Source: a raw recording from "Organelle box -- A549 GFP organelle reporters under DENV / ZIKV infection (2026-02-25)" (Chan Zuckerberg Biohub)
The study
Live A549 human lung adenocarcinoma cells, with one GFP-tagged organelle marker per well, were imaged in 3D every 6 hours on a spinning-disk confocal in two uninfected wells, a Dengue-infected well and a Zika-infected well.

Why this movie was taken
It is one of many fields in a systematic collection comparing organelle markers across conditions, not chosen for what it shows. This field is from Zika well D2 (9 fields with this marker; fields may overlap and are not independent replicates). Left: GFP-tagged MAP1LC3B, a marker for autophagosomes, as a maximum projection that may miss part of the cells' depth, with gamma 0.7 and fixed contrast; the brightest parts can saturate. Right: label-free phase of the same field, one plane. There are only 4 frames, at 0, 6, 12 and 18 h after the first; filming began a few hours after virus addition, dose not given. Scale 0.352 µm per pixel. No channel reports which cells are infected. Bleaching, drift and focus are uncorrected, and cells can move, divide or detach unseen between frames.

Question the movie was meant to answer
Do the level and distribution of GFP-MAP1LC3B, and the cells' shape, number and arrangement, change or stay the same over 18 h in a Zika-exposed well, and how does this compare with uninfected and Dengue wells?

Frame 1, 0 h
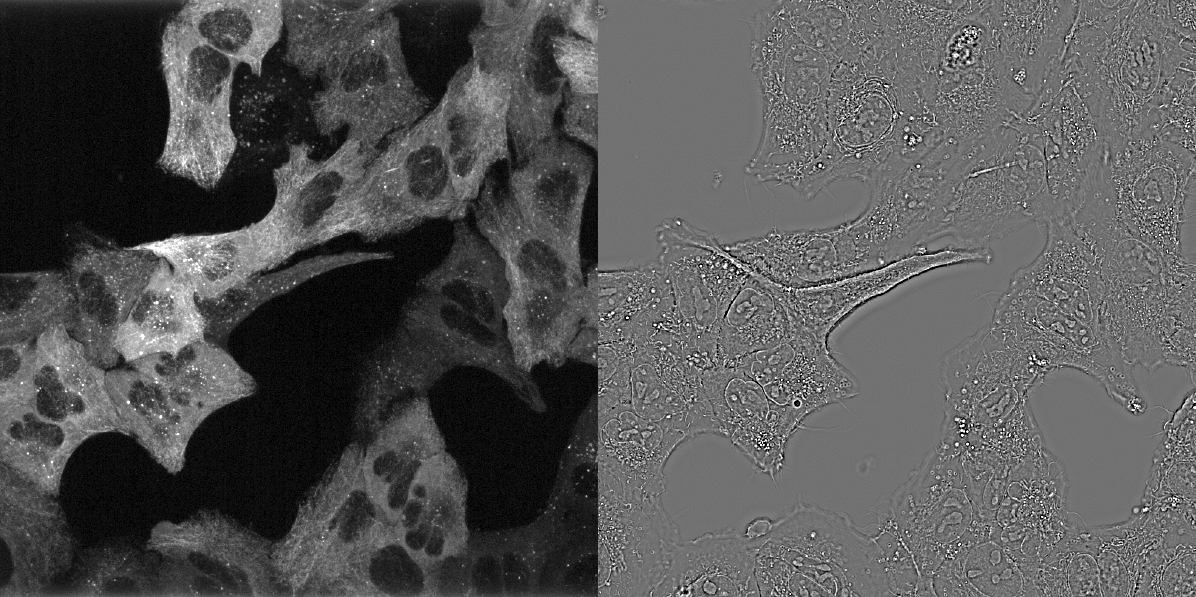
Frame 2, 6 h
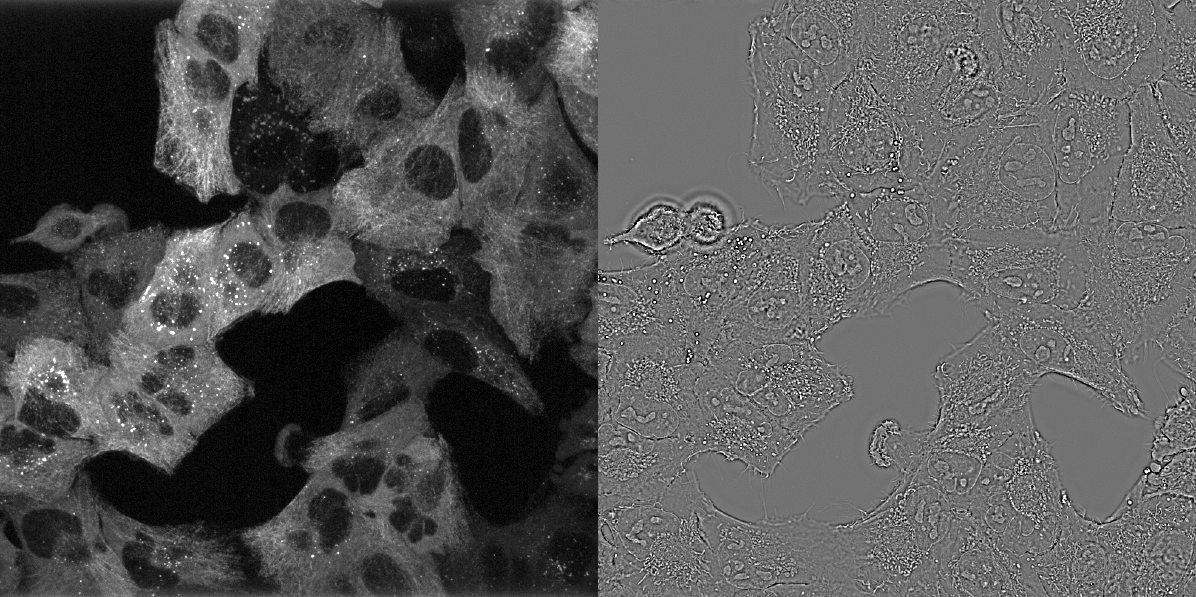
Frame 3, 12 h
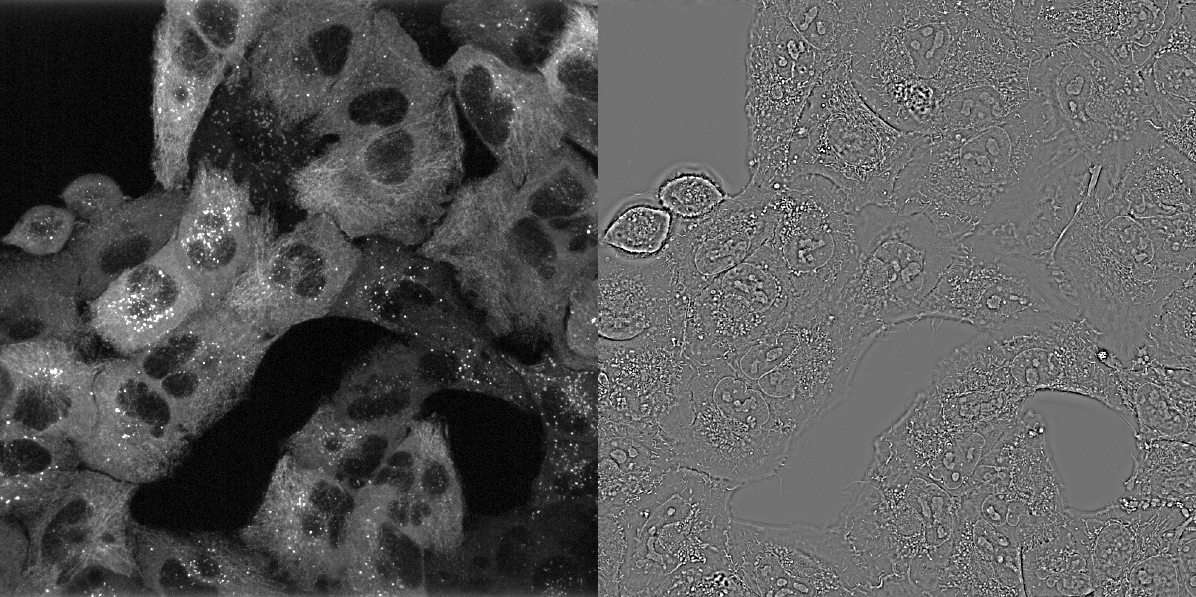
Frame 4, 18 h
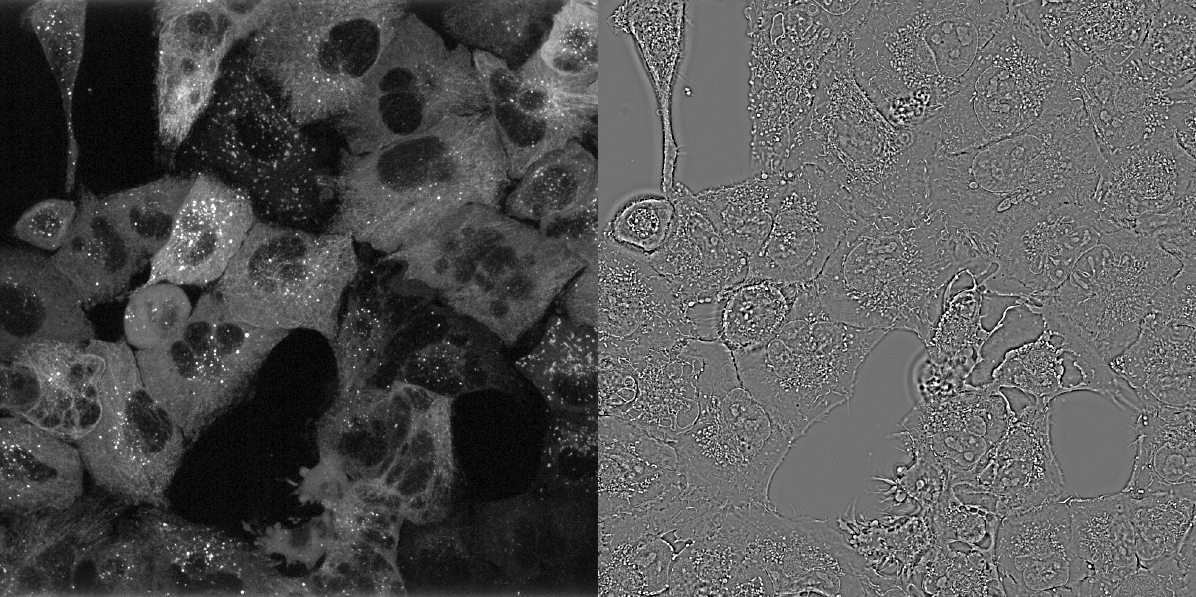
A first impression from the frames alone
A compact juxtanuclear LC3B cluster may precede giant vacuolation in the same cell. Frames: a cell at the island's left edge packs LC3B puncta into one tight cluster beside its nucleus at 6 h. A broader, irregular bright cluster sits in the same place at 12 h. At 18 h that place holds a cell whose cytoplasm is divided by LC3B-bearing strands around many LC3-poor compartments. The other heavily punctate cells, with scattered perinuclear puncta, do not vacuolate this way. Inference: the arrangement of LC3B, collapsed into one patch rather than dispersed around the nucleus, may mark cells committed to vacuolation better than puncta number does. The earlier notes judged puncta number alone a poor predictor. Identity across 6 h gaps is probable but not proven.

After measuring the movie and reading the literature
Clustered autophagy dots before vacuoles: not a marker
One cell in a Zika-exposed well gathered its autophagy-marker dots into a patch beside the nucleus and was probably the cell that later filled with vacuoles, but most places where similar patches were found showed no clear vacuoles later, and four groups of vacuolated cells had no such patch at the frames checked.

The test this claim needs, following each cell continuously with a nuclear and an infection marker, cannot be run on four frames taken 6 h apart. What can be tested mostly came out against it.

The sequence itself is seen in one probable cell. LC3B puncta are autophagosome-related and are often drawn towards the nucleus (established knowledge). At 6 h a cell at the image edge holds a bright juxtanuclear group, partly a ring over a granular phase patch. At 12 h the group is smaller and tighter, not broader: 21 bright puncta of median radius 5.7 µm become 10 of 3.7 µm. At 18 h the place holds a cell with many LC3-poor compartments, several outlined in phase, with GFP well below cytoplasm and far above cell-free background. They are most likely vacuoles. A persistent patch and the neighbour order suggest one cell, but its nucleus cannot be followed. Drift is negligible. Projection and saturation may exaggerate tightness; they do not readily make the compartments.

The interpretation is not supported. One detection rule, applied to this and five other movies, gave 20 compact detections at 0-12 h, in at most 19 cells, including one uninfected and one Dengue example. All 20 places were inspected. Besides the reference, three detections in two Zika-exposed cells are possibly linked to vacuole-like change; the other 16 places show no clear vacuolation at 18 h, though several cells had moved. Three clusters still in place at 18 h, two in Zika fields and one uninfected, show no vacuoles. Conversely, four vacuolated cells or groups in Zika and Dengue fields had no passing cluster at 6 or 12 h.

Three results speak against my reading. The 12 h reference cluster is tied for tightest of 182 comparable windows; the other is in an uninfected cell. At a stricter cut the 6 h reference is one of only five detections, though it ranks 68th of 443 by local density. And up to three of at most 19 cells may be positive without a counted base rate, so modest enrichment is not excluded. The cut was also chosen after seeing the case.

Vacuolation is a known Zika effect. The nearest paper opened, a review, describes ER-derived vacuoles and paraptosis-like death; another describes Zika-induced vacuoles in neural progenitors, and LC3 dots rise in infected endothelial cells. The record reports nothing on this. Only the order, patch then vacuoles, remains unreported in what I read, and it rests on one probable cell. Infection of this cell, vacuole origin and any causal link are untested. Filming every 10-15 min with a nuclear marker, then viral and ER staining, would settle it.

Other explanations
1) A true early marker of commitment (~8%). For: one probable and two possible cells; extreme tightness at 12 h. Against: three stationary counterexamples and four vacuolated cells or groups without a passing cluster.
2) Different cell or merged neighbours at 18 h (~15%). For: image edge, two dark bodies at 12 h, nucleus not followed. Against: neighbour order and persistent patch.
3) Compartments are nuclear lobes (~7%). Some cells show several dark lobes at 0 h, but here phase shows smooth bodies without clear nucleoli, and GFP is mostly above that of nuclei.
Contributing, not exclusive: the puncta sit over a granular organelle territory at 6 h; near-centrosomal gathering is inference. Maximum projection stacks puncta from different depths and can make a patch look tighter; saturation merges and clips peaks. These could produce part of the compactness. They do not readily produce the 18 h compartments, because projection tends to hide LC3-poor spaces and phase, a single plane, outlines several.

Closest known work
Nearest opened: PMC6971992 (passages), a review reporting that time-lapse and electron microscopy (Monel et al. 2017, EMBO J) showed extensive ER-derived vacuoles and paraptosis-like death in Zika-infected cells. Same: large vacuoles. Differs: no LC3 arrangement as a precursor in the passages read. What is left as new is only the order 'LC3 patch, then vacuoles', seen in one probable cell.
PMC9555206 (passages): Zika-induced vacuoles in neural progenitors, reduced by heparin; no LC3 precursor in passages read.
PMC7697661 (passages): autophagic vacuoles by EM in Zika-infected neural progenitors.
PMC5977252 (passages): Zika raises the share of HUVEC with LC3 dots; arrangement and fate not in passages read.
PMC10754076 (abstract and introduction passages): flavivirus gathers ER into perinuclear replication compartments in live cells; concerns ER.
PMC8938451 (not opened; search result): dynein-linked juxtanuclear concentration of endolysosomes, an ordinary route to such clusters.
Monel et al. itself was not found and not opened.

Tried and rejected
Tests that could not be run: continuous tracking, infection status, vacuole origin, and an association statistic (too few followed cells, no base rate, fields of one well not independent). A low puncta threshold counted microtubule-like texture and was rejected. Phase-panel drift registration gave implausible shifts and was not used. The compactness cut was chosen after seeing the case; a check shows results at other cuts: counts run from 38 (>=8, >=40%) to 5 (>=13, >=48%), and at >=8 or >=9 with >=70% only the 12 h reference and a Zika 2 0 h cell remain (the latter looks like an elongated cell; no clear vacuoles at its place later). At 12 h the reference has 9 puncta and misses the main cut. Hand-window radii depend on placement.

